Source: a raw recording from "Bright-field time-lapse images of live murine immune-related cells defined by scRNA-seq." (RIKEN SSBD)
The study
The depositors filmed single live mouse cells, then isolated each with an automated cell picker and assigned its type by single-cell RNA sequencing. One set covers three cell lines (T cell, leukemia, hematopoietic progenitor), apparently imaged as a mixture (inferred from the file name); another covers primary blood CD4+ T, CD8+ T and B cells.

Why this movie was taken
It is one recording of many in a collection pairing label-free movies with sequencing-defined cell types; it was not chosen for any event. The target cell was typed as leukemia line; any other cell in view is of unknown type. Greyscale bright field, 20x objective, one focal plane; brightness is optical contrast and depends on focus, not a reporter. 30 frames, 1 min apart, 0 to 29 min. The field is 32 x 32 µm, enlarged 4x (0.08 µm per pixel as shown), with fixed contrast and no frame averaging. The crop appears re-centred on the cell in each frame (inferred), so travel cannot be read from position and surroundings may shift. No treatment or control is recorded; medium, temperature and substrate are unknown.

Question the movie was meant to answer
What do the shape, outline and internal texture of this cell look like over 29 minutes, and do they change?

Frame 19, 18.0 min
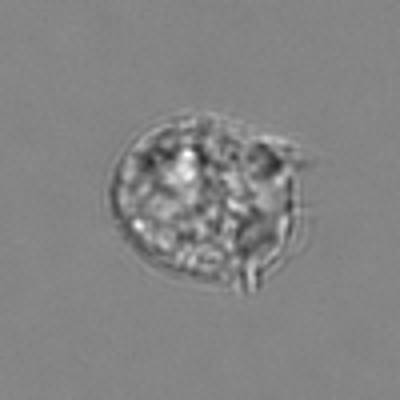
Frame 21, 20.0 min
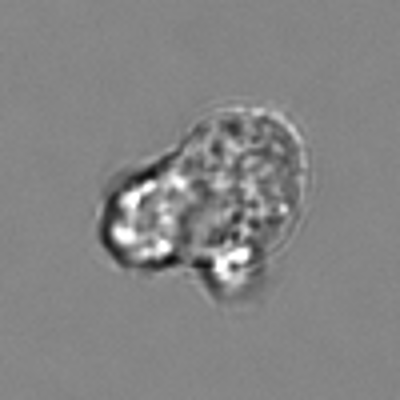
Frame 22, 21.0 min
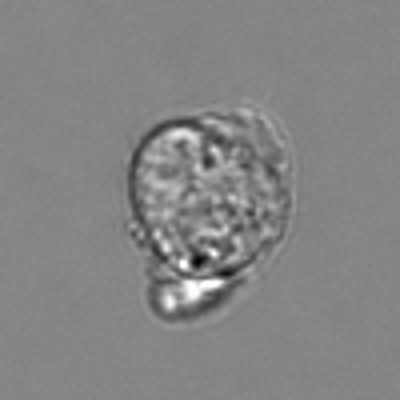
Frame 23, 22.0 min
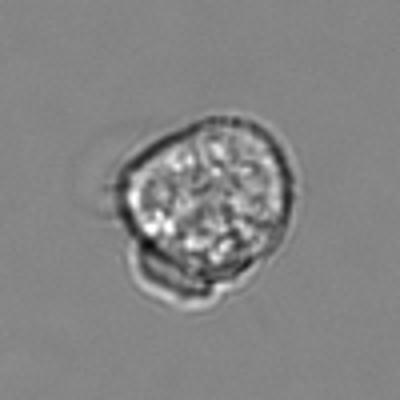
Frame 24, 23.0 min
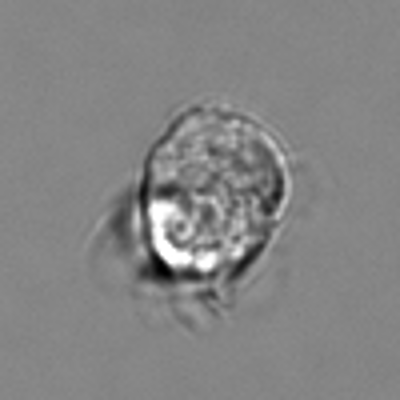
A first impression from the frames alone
The protrusive pole may settle several minutes before the lasting two-part form. Seen: until about 13 min, large protrusions appear on the top, left and right flanks in turn. From 15 min most fall on the lower half of the cell. From 20 to 28 min every frame has a lobe, cap, refractile patch or mass around the same end. Even the 20-to-21 min rounding leaves a cap there. The clear flap at 24 min is the main exception. This revises the notes, which placed lasting polarity at about 25 min. Inference: the cell may keep a memory of one pole (a local actin, contractility or adhesion state) through repeated collapses, then commit. A site kept for nine frames also argues against free rolling in that period.

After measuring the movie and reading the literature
One cell's bright side held for eight minutes
In one filmed mouse leukemia cell the optically strongest region stayed on the same side from about 20 to 27 minutes, but the outgrowths did not measurably settle there, the evidence that this began before the lasting two-part shape is weak, and memory of the site was not tested.

This is one cell with one transition, and the key tests for memory could not be run: no surface mark, no reporter, no focal stack, one frame a minute. The outline test came out against the finding.

The cell begins as a nearly round body throwing out flaps, blebs and spikes. From 25 min it is a two-part form, a dim granular lobe joined to a refractile mass. The first reader proposed that the protrusive pole was fixed from about 15 min and perhaps remembered through collapses.

I segmented every frame and measured the direction of the largest outline excess and of the strongest optical contrast. The outline does not settle: resultant 0.14 raw at 15 to 27 min, 0.41 after correcting two misassigned frames, neither different from shuffled order. Outgrowths favour the lower half in 10 of 13 late frames against 6 of 15 early ones after that correction (p=0.07), or 8 of 13 without it (p=0.45). At 24 min the largest one, a flap, is on the opposite flank. From 15 to 19 min both directions are scattered, so the early onset fails.

The optical side does hold. In 8 of 8 frames from 20 to 27 min it lies within 71 degrees, the longest such run in all four versions of the measure (shuffled p 0.002 to 0.033). Three of these frames are the two-part form itself. For the five frames before it, the clustering is significant at a window of five frames in three of four versions, but not at three, six or seven frames for the main measure. The frame at 20 min is already strongly lobed. I therefore do not claim that an asymmetry came before the shape change, only that this is possible.

Memory is untested. Something is visible on that side in each frame, so structures lasting minutes suffice, and no full disappearance and return is seen. Contrast depends on focus, so one plane through a tilted or lifted cell could produce the bright side. Averaging and re-centring would not. Rolling cannot be judged, since texture is lost between frames here although the test works in a T cell movie.

None of five other movies makes this transition. One leukemia cell, polar throughout, has a similar late run without it, which speaks against reading the run as a commitment signal.

The record does not mention it. The nearest opened paper describes blebbing progenitors switching to a lasting polar form; another finds that HL60 cells choose late without amplifying earlier asymmetry. What is left is one more example of ordinary spontaneous polarisation.

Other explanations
1. Tilt, lift-off or local tether, so that the bright end reports height and focus. For: one focal plane; dark ring with bright core at 26 min, crescent at 23. Against: discrete lobes and cap on that side at 20-22 min. Needs a focal stack; cannot be run. About 28%.
2. Chance plus slow turnover of large structures, picked out after watching. For: outline p=0.32-0.98, lower-half p=0.07-0.45, window-length dependence, one cell. Against: 8-frame optical run, p 0.002-0.033 with start free. About 17%.
3. Memory of one pole through repeated collapses (first reader). Needs a full disappearance followed by return to the same marked membrane: neither is seen at 20-27 min, and no surface mark exists. About 5%.
4. Rolling. Needs a mark or lasting texture. Run: lag-1 polar texture correlation 0.17 against 0.16 for distant frames, uninformative here; the method works in T cell plate7_28 (0.30 against 0.15). So 'a kept site argues against free rolling' is untested.
5. A second cell at 27-29 min: open for those frames; not needed for 20-26 min (area 196-212 um2, within this cell's ordinary range).

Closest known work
Nearest: PMC4328143 (opened): blebbing zebrafish progenitors switch stochastically to a stably polarised bleb form through contractility fluctuations maintained by cortical flow. Same: blebbing to lasting polar shape. Differs: species, raised contractility, reporters. Left as new: only one bright-field example in a mouse leukemia line, without mechanism.
PMC7877599 (opened): ~20 s memory of pseudopod position and ~2 min memory of polarity axis in Dictyostelium, similar types in neutrophils and mesenchymal stem cells. Differs: pseudopod-resolved migrating cells; 1-min sampling here cannot test either.
PMC2808253 (opened): sequential blebs can extend from one region in nocodazole-treated CCRF-CEM T cells. Differs: drug-treated, migrating.
PMC10150694 (opened): HL60 cells choose late between competing fronts, with no evidence that earlier asymmetries are amplified. Differs: polarised cells in channels; it speaks against reading early asymmetry as commitment.
PMC9337749 (opened): review of bleb positioning.
Abstract only: PMC7465517; PMC10553818.

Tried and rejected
Outline excess from the inscribed circle: fails at 23 and 26-27 min; raw and corrected values both given. Farthest tip: no late clustering. Polar texture for rotation: uninformative in this cell. Window-length and mask-size check removed my earlier, stronger statement that an asymmetry precedes the neck by five minutes. Long optical runs also occur in plate7_28 (12 frames) and plate10_67 (9 frames) where a side is fixed all along (shuffled p=0.59, 0.87), and in plate16_7 (p=0.010), so a lasting bright side alone is not evidence of commitment.
Data handling: fixed contrast, no frame averaging and no dropped frames, so averaging did not make the run. The depositors' re-centring could shift position but not angle measured from the cell's own mask, assuming the crop does not rotate. Single-plane projection of a tilted cell could produce the bright side. Crop truncation affects 28-29 min only.

